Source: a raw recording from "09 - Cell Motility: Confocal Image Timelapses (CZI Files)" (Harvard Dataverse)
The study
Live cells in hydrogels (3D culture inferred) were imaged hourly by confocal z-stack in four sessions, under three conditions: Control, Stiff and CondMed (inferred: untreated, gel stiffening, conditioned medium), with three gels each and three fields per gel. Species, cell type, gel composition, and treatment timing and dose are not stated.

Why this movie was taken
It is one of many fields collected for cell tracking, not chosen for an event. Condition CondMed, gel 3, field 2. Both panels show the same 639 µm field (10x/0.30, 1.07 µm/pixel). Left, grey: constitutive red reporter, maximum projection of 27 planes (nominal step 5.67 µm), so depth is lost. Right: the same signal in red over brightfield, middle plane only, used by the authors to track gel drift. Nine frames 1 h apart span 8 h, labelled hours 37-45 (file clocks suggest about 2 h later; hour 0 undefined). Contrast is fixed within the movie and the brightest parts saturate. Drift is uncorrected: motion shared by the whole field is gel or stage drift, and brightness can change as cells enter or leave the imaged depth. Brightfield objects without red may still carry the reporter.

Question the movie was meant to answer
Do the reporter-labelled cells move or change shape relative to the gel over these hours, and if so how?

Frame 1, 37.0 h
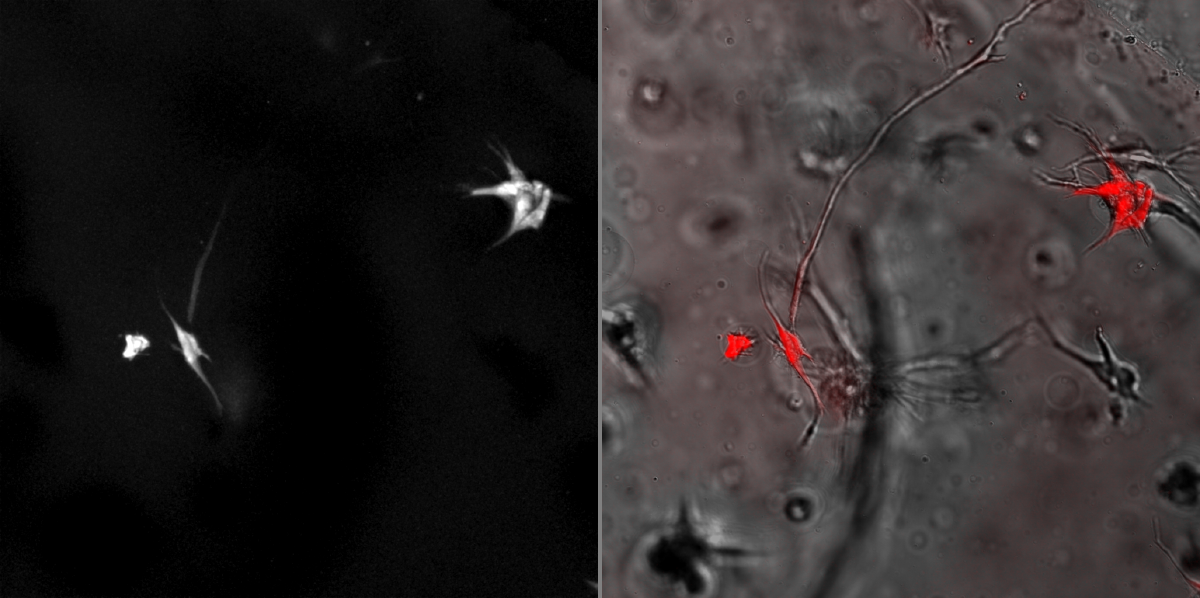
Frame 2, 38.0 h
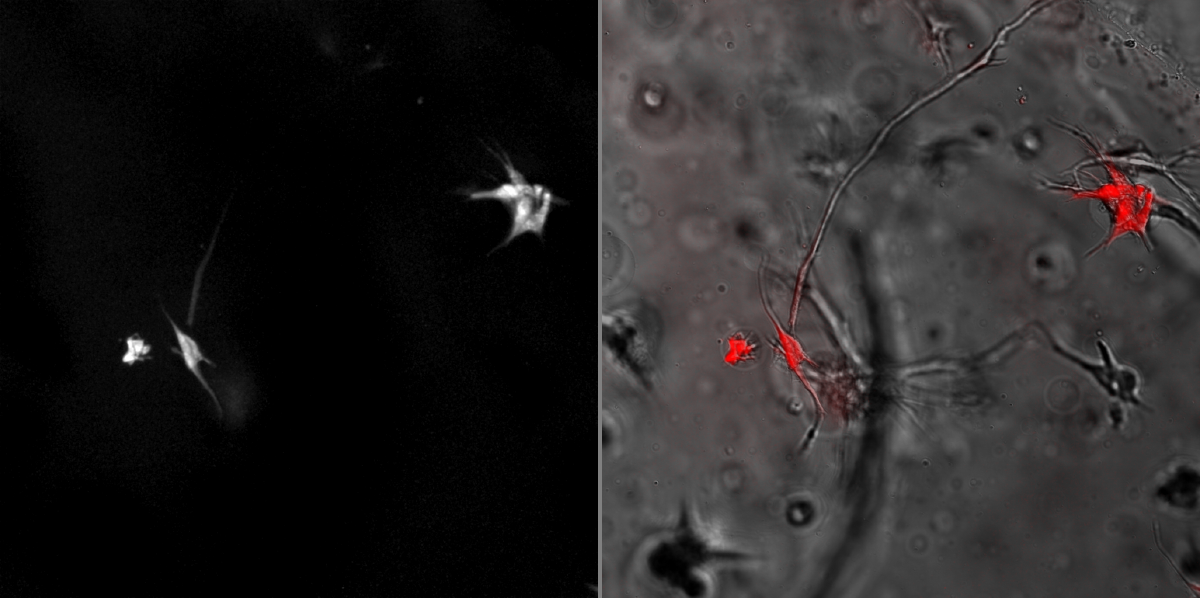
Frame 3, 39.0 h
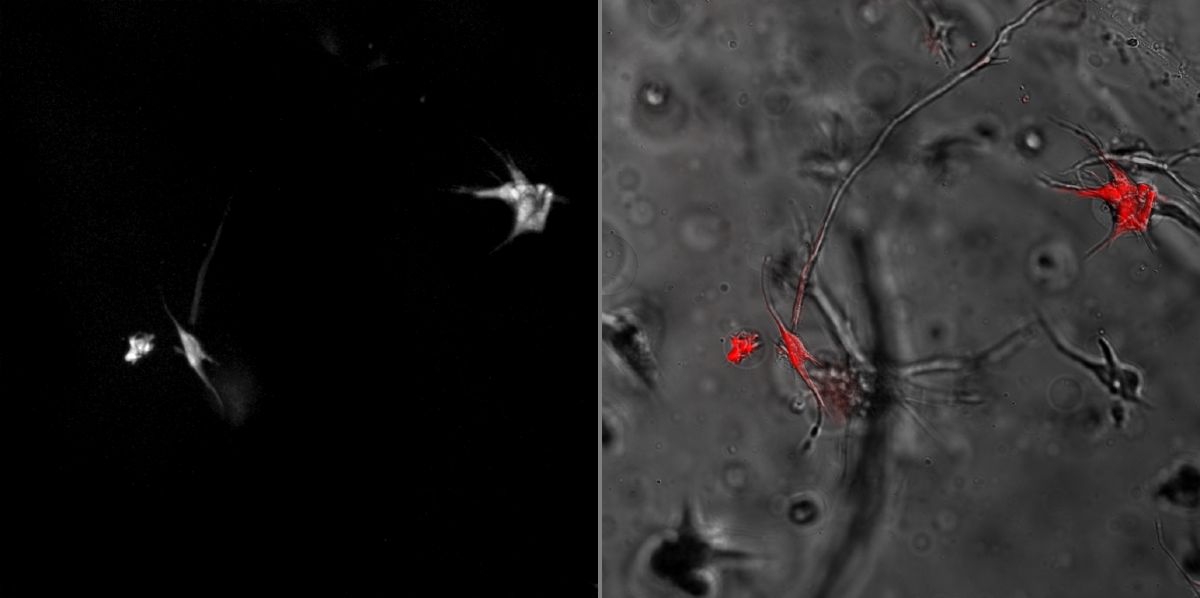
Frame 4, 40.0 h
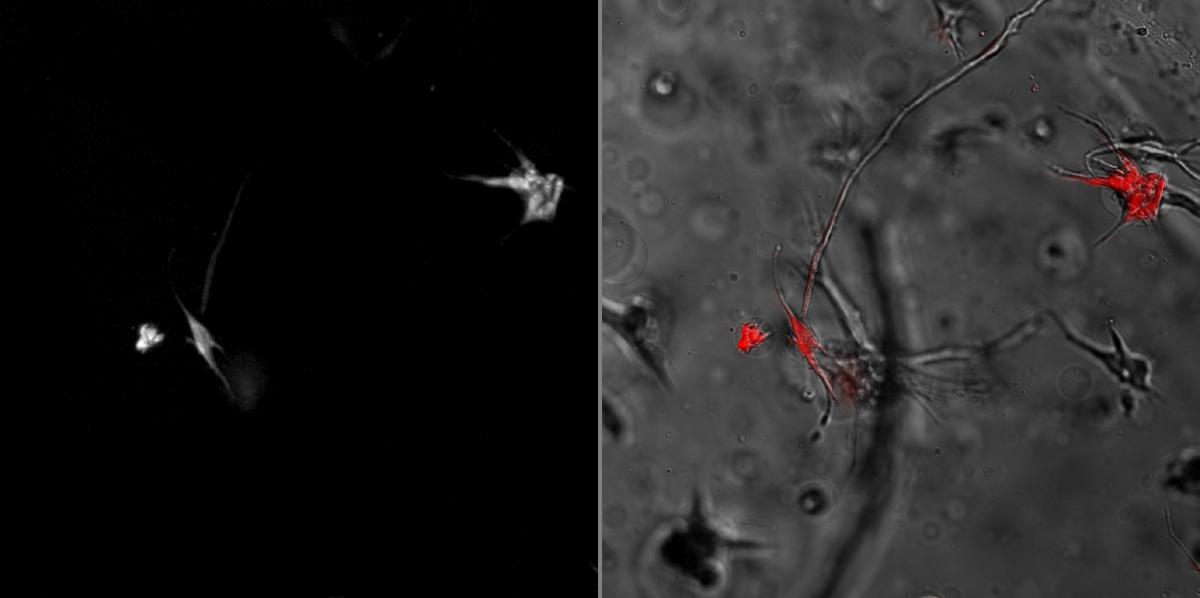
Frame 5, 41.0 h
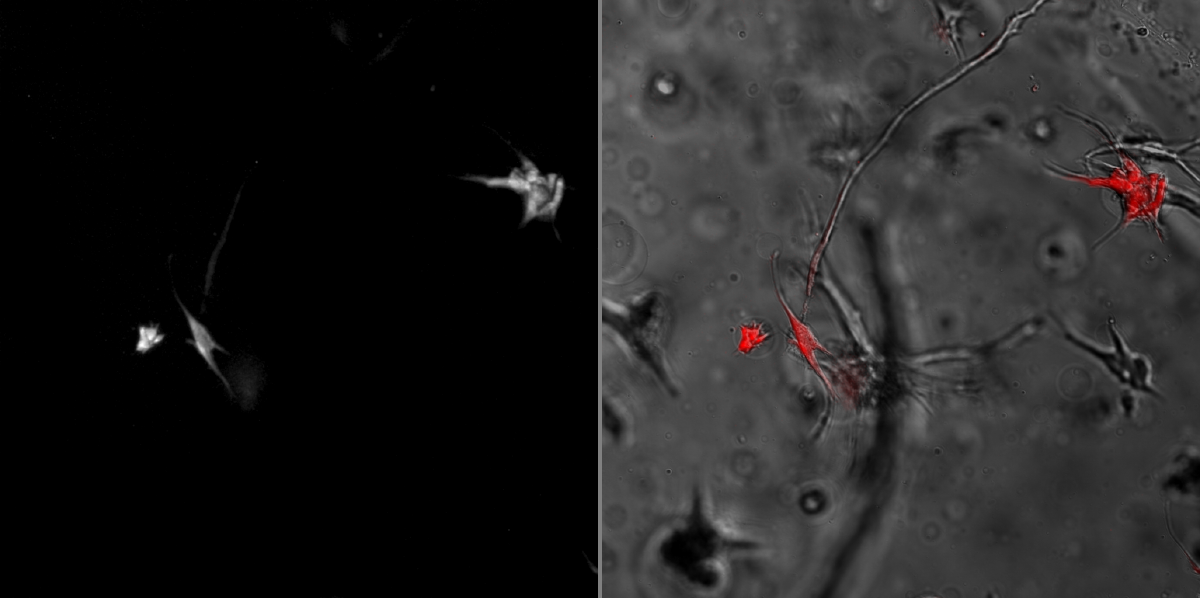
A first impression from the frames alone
An unlabelled dark body seems to travel tens of micrometres per hour toward the gap between the spindle's arm and the long process. Seen in frames: a dark, blurred body lies above the compact cell at 37 h. At 38 h a similar body sits farther toward the spindle. At 39 h a textured, better-focused dark body lies between the tip of the spindle's upper arm and the long process. By 40 h that place is clear. Nearby gel landmarks barely move between 37 and 39 h, so shared drift does not explain the shift. Measured by eye against the compact cell, the steps are roughly 30 and then 50 µm. A vaguer darkening beside the spindle at 40 h and a dark patch near its lower end at 41-42 h could be the same body, but that link is weak. Inference: this could be one small unlabelled cell moving fast, possibly in an amoeboid way or through existing gaps, while the labelled spread cells stay anchored. The earlier notes missed it and found translocation absent only for the three labelled cells. Alternatives are drifting debris, fluid above or below the gel, or separate objects passing through focus.

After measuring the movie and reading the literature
A fast dark body crosses the gel field
In one hydrogel movie a blurred, cell-sized dark body with no visible red label travels about 280 µm in five hours past red-labelled cells whose bodies stay put; it is more likely a crawling cell at another depth than debris, but its identity, its label and its way of moving could not be tested, and a fainter round body moves at similar speed in an untreated gel.

The tests that would decide what this body is could not be run: the decoded files hold one brightfield plane per hour, so its depth, its label and whether it is alive are untested. One measurement also went against a simple cell reading. In a Control gel (gel 2, field 2) a faint round ring-like body moves about 69 and 54 µm/h at 40-42 h, down the image as this one does at those hours. That fits passive transport as well as crawling, and it removes any link to conditioned medium.

What is seen is firm. In this movie one compact dark body dominates the central brightfield in six of six frames from 37 to 42 h and is lost afterwards. It starts above the compact cell, passes the gap between the spindle's arm and the long process, crosses the spindle and reaches its lower end. Steps are 27, 54, 91, 76 and 32 µm, a path of 280 µm and a net 250 µm. Each position is dark only in its own hour. Among 720 orderings of the positions, time order and its reverse are the shortest. Local registration error is half a pixel or less, and spindle and compact-cell centres move 3 px or less. The 76 µm step occurs without field drift, though the 91 µm step coincides with the one large jump of the field. The first reader was right about 37-39 h and too cautious about 40-42 h.

A motile cell remains the best explanation, about 60%. The body is cell-sized, turns smoothly, and two of five other movies contain dark out-of-focus bodies that pull in processes and round up like cells, though they travel only 60 and 110 µm net. Debris or a detached cell in fluid is about 32%. The outline seems to change, but blur and overlapping processes contaminate that evidence. The Stiff field could not be judged.

'Unlabelled' and 'amoeboid' are not supported. No red spot is seen, but the body may lie outside the fluorescence stack. The speed is high against 2.9-4.4 µm/h for H1299 in collagen and would suit a surface or interface, which is inference.

The record does not mention it and no source paper was found. The nearest opened paper, PMC3857815, already describes rounded and elongated migration in synthetic gels. What is left is one unidentified fast body, useful mainly as a caution that reporter tracking may miss it. Checking every plane of the original stack is the next step.

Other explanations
1. Loose debris or a dead or detached cell carried or sliding in fluid above or below the gel, about 32% (raised after). For: blurred, no reporter spot, leaves after 42 h, shared downward heading with the round body in Control Gel2, and the largest step (91 µm) coincides with the one large stage or gel jump. Against: first two steps go mainly right, a 76 µm step occurs with no field drift (0.3 px), no jitter or return, no rigid constant outline. 2. Different objects coming into focus each hour, about 5%. Hourly single-plane sampling cannot exclude it, but there is one dominant central body per frame on the shortest ordered path. 3. Focus change of a stationary labelled cell or process, about 2%: labelled bodies shift 3 px or less. 4. Gel or stage drift, under 1%: residual at most 0.5 px. Processing artefact: a temporal-median difference can create ghosts, but the body is visible in unprocessed frames 1-3 and 5-6; brightfield is a single plane, so no projection is involved there. The one-plane excerpt could make a depth change look like appearance, loss or shape change, but not a 250 µm lateral track of one object.

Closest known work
Nearest opened: PMC3857815 (passages), HT-1080 and dermal fibroblasts migrating in MMP-degradable PEG gels, with rounded, contractile, blebbing modes. Same: rounded and elongated cell migration in synthetic gel. Differs: identified cells, 15-min sampling, populations. PMC5293277 (passage): H1299 at 2.91-4.37 µm/h in collagen, faster with Matrigel and with rounded amoeboid forms. Same: 3D time-lapse motility. Differs: known cells, much slower in collagen. PMC5936769 (opened, no speed passage matched): dendritic-cell 3D migration, a loose analogue. PMC4328143 (abstract only): fast amoeboid cells in zebrafish embryos. Left as new: only one unidentified fast body beside anchored labelled cells in this dataset.

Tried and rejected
Drift. Fixed objects blinking in focus. Random linking. Extending the track to 43-45 h. My own first statement that Control fields had no comparable mover: withdrawn after a more sensitive look. A soft dark patch at upper right of Control Gel2 field 2 in frames 3-4 is transient and not explained. Automated linking in all movies gives false tracks where registration is poor. Haze holes for depth: large dark cells and a sister-field body leave holes, this body leaves none at 37-38 h; too ambiguous to use, and a difference from the cell-like bodies.

